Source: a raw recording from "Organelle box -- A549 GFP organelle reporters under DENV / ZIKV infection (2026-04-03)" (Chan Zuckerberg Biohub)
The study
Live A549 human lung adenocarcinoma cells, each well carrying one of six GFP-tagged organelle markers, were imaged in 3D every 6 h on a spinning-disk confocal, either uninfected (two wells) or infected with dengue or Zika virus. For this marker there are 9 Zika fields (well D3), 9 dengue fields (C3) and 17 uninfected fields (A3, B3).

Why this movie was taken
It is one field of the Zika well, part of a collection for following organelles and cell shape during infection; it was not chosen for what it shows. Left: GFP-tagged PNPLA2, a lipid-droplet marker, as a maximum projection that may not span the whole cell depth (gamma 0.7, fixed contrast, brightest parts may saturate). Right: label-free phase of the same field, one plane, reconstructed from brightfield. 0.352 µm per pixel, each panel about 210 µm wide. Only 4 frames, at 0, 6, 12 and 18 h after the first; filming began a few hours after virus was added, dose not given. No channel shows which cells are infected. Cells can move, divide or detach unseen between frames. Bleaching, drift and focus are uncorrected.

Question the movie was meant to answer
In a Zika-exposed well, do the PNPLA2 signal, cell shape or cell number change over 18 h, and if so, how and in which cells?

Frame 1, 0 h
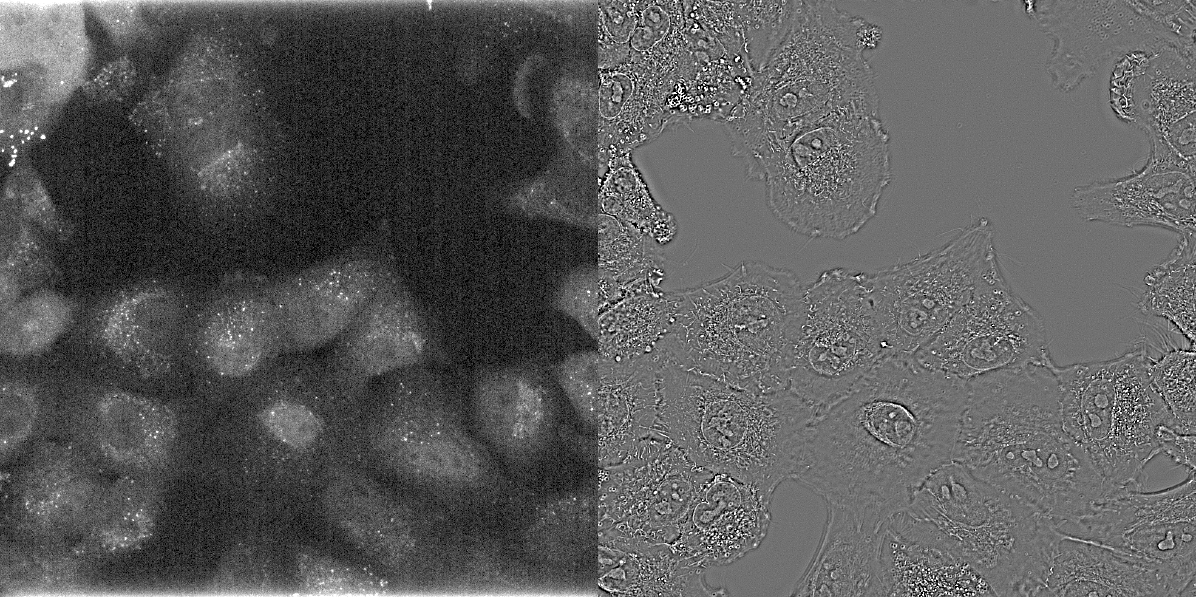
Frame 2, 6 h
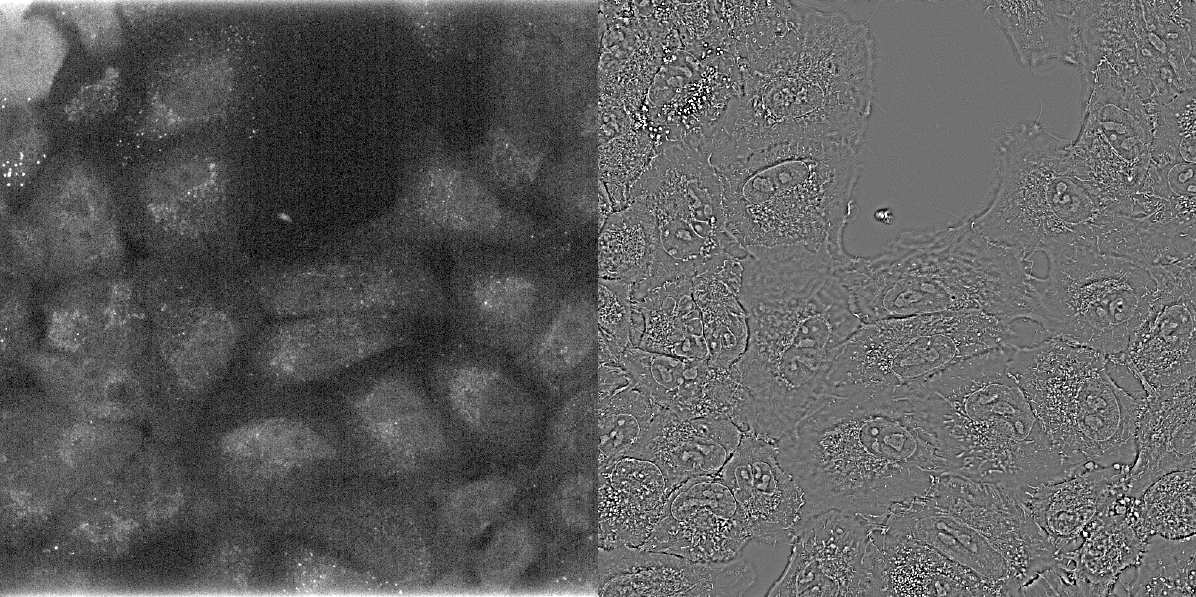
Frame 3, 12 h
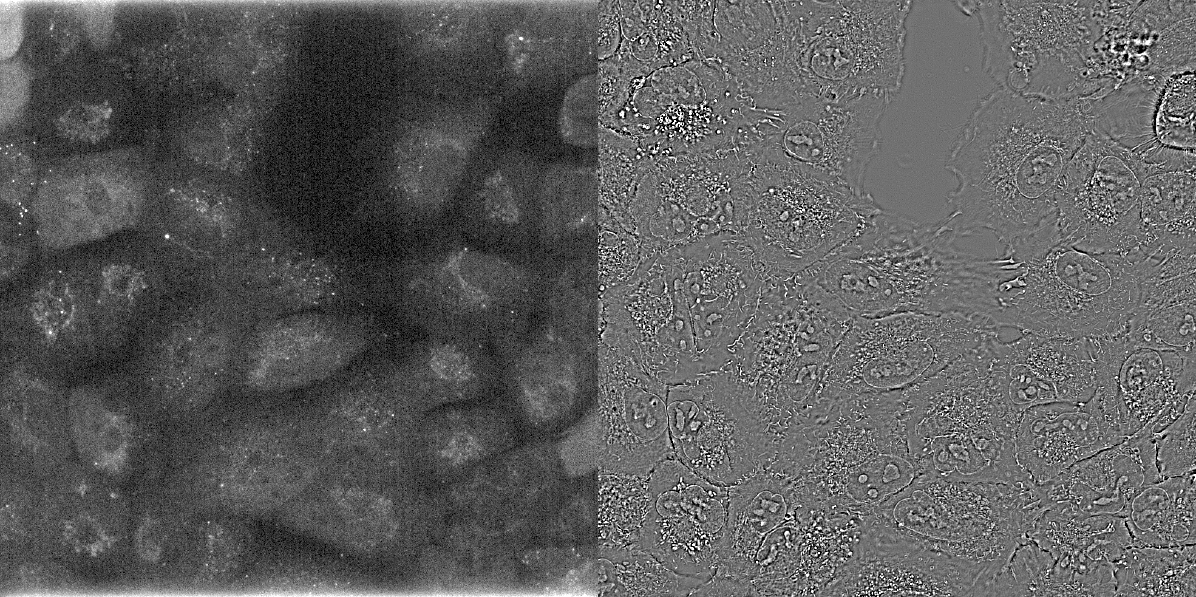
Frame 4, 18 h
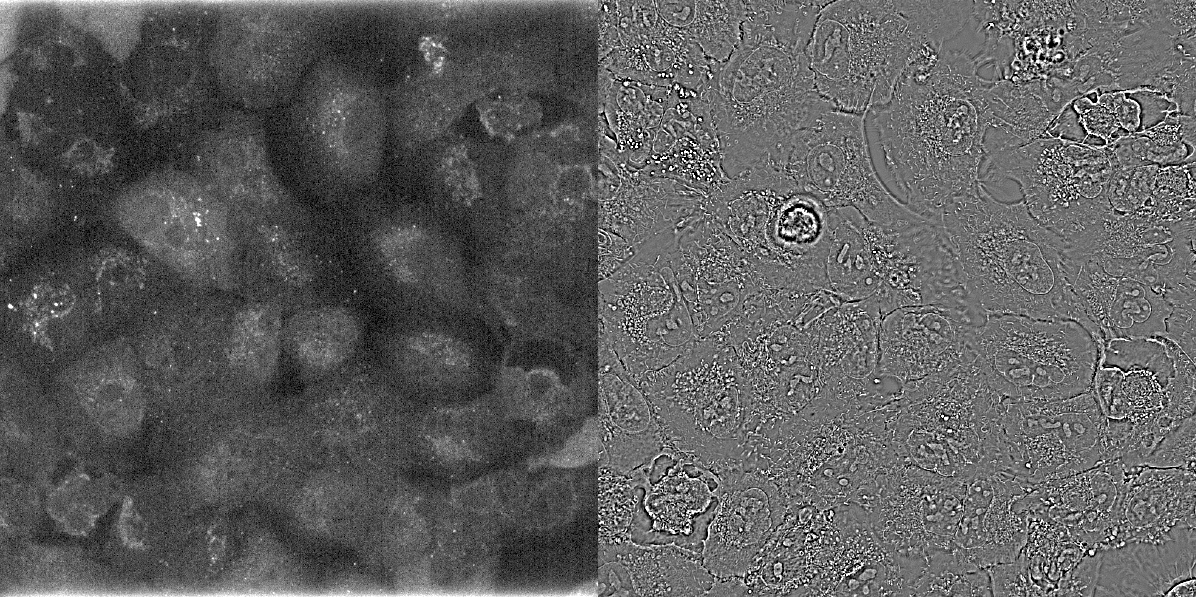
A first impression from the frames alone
Three separated cells show ragged contraction within an otherwise spread sheet. The cells have drawn into irregular refractile bodies with thin or bare margins and tethers, and at least two contracted between 12 and 18 h. Their separation argues against one local injury. Asynchronous infection damage, anoikis-like or crowding-related death with failed extrusion, or reversible hypercontraction could each explain it. A second Zika field had similar cells and three uninfected fields had only smoother ones, but one Zika well cannot separate virus from well effects.

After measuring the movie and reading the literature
Scattered cells contract raggedly in a Zika-exposed well
At the last time point in the one well given Zika virus, 2-3 scattered lung cells in each of 3 fields had pulled in raggedly while staying tied to their surroundings, and no such cell was seen in 3 dengue or uninfected fields, though smoother contracted cells were, so a viral cause remains untested.

Three tests this claim needs could not be run: a death or infection marker, a second Zika well, and frames after 18 h. Cause and fate are therefore open.

What is seen holds. At 18 h, 3 cells far apart in a nearly closed A549 sheet have drawn in to a granular body with a scalloped edge, while strands tie them to the outline of the area they covered. By hand-drawn outlines the bodies fill about 0.33, 0.53 and 0.44 of their footprints. The separate GFP projection shows the bays at 0.41-0.55 of body brightness, so phase reconstruction alone did not make them; haze remains, and large vacuoles are not excluded. The lower-left cell was spread with a clear nucleus at 12 h, the right-hand one probably so; the upper-right was probably already contracted.

It repeats within the well: 8 ragged cells in 3 of 3 Zika fields, all at 18 h, and none in 1 dengue and 2 uninfected fields at any time. In a shuffled gallery, scored by someone who had seen the fields, all 8 ragged crops were Zika at 18 h. The same-time comparison, 8 of 19 against 0 of 7, gives only p=0.06, and fields 3/3 against 0/3 give p=0.10, neither from independent samples.

Several results cut against a Zika-specific reading. Smooth contracted cells in uninfected1_5 have equally dark bays, and the one at 0 h had been replaced by spread cells by 6 h. One of 7 ragged cells lacked dark bays. Ridge length did not separate the wells, and phase contrast rises with time in all of them, although dengue nearly matches Zika there without ragged cells. Rounded or blebbing cells also occur in dengue. Only the scalloped outline, an eye-scored trait, marks the Zika well.

I infer, at about 55%, that single injured or dying cells contract while still held in place; a blebbing cell in ZIKV_4 at 12 h fits. Zika infection of those very cells I put at 30%, below a well, position or density effect at 40%. Mitosis fits poorly: no plate, irregular outlines.

The record has no paper and does not mention this. The nearest paper opened shows shrinkage and blebbing in Zika-infected A549 at four days, mainly without RIG-I; a review places A549 apoptosis near 48 h; contraction is a common viral cytopathic effect. What might be new is only the tethered form and early timing, and my searches were few. Next: blind scoring of all 35 fields by a fresh observer, then replicate wells with caspase, permeability and antigen stains.

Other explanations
1. Well, position or density effect, not virus: 40%. For: one Zika well; unopened fields could differ. Against: dengue was about as closed at 18 h (low-texture area 0.027 versus 0.003-0.070 in Zika) with 0 ragged cells; uninfected1_5 (0.053) had only smooth ones. uninfected2_0 was sparser (0.153), so a weaker control.
2. Reversible hypercontraction: 20-25%. For: 1 uninfected cell contracted with gaps at 0 h was replaced by spread cells by 6 h, probably itself re-spread, and its bays were as dark. Against: smooth concave edge, not scalloped. Recovery of the ragged cells cannot be tested.
3. Mitotic rounding: 5-10%. For: nuclear outline lost, retraction fibres. Against: no plate, flattened irregular outlines; a rounded cell in dengue at 12 h, probably mitotic, is smooth.
4. Vacuoles rather than bare margins: 10-15%. For: ring of bays in ZIKV_5 looks bubble-like; GFP would be low in vacuoles too. Against: open polygonal bays outside the GFP body, some neighbouring gaps crossed by fine fibres. One phase plane cannot settle it.
5. Anoikis or failed extrusion: not separable here from other injury.
6. Processing: phase reconstruction and rising contrast can sharpen edges, but 6 of 7 cells have dark bays in the separate GFP channel.
Percentages are for overlapping explanations (cause and process) and need not sum to 100.

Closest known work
Nearest: PMC7349056 (opened, passages): Zika in A549; shrinkage and blebbing imaged 4 days after MOI 0.1, in the section on RIG-I knockouts; wild type kept confluency over 6 days. Same: virus, cell line, shrinkage. Differs: later, and no tethered scalloped form in the passages read. Left as new: only the form and its earlier timing, if virus-caused.
PMC8835863 (opened, passages): review; mitochondrial apoptosis in Zika-infected A549 at about 48 h; cites paraptosis-like vacuolation. Differs: later, biochemical markers.
PMC5425256 (opened, passages): vaccinia causes ROCK-dependent contraction with respreading in HeLa; says contraction and blebbing are common in viral cytopathic effect. Differs: virus, cell, hours.
PMC6249643 (opened, passages): label-free imaging; rhinovirus-infected HeLa become branched at 12-14 h, then round at 16 h. Differs: virus, cell.
PMC7810754 (not opened, abstract): apoptotic extrusion in monolayers, with actin structures in neighbours. Differs: no virus.

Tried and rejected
Bay detector returned zero in every frame, including visible positives; discarded. Total length of long bright ridges at 18 h was 334, 470, 362 px in Zika but also 257 (18 h) and 447 (0 h) in uninfected1_5, 305 in ZIKV_4 at 12 h and 217 in dengue at 12 h: it does not separate the wells.
Shuffled, unlabelled gallery of 60 ridge-rich crops scored before unblinding: 8 ragged, all Zika 18 h (8 of 19; 0 of 15 earlier Zika; 0 of 26 dengue or uninfected crops, recounted from the a check list: dengue 13, uninfected 13). The p=0.0003 in a check used 27 and mixed time points; it is withdrawn. The fair same-time test is 8/19 against 0/7, p=0.06, and against earlier Zika p=0.005, both treating crops as independent, which they are not. I had already seen the fields, so blinding was weak. Candidate ranking by ridge density samples contrasty fields more (only 3 crops from uninfected2_0).
GFP bay/body test does not separate ragged from smooth uninfected cells, and failed in 1 of 7 ragged cells. Cells per field were not counted, so no per-cell rate is given. Five movies opened, the limit; two other folders on disk (other3, other9) were not used.

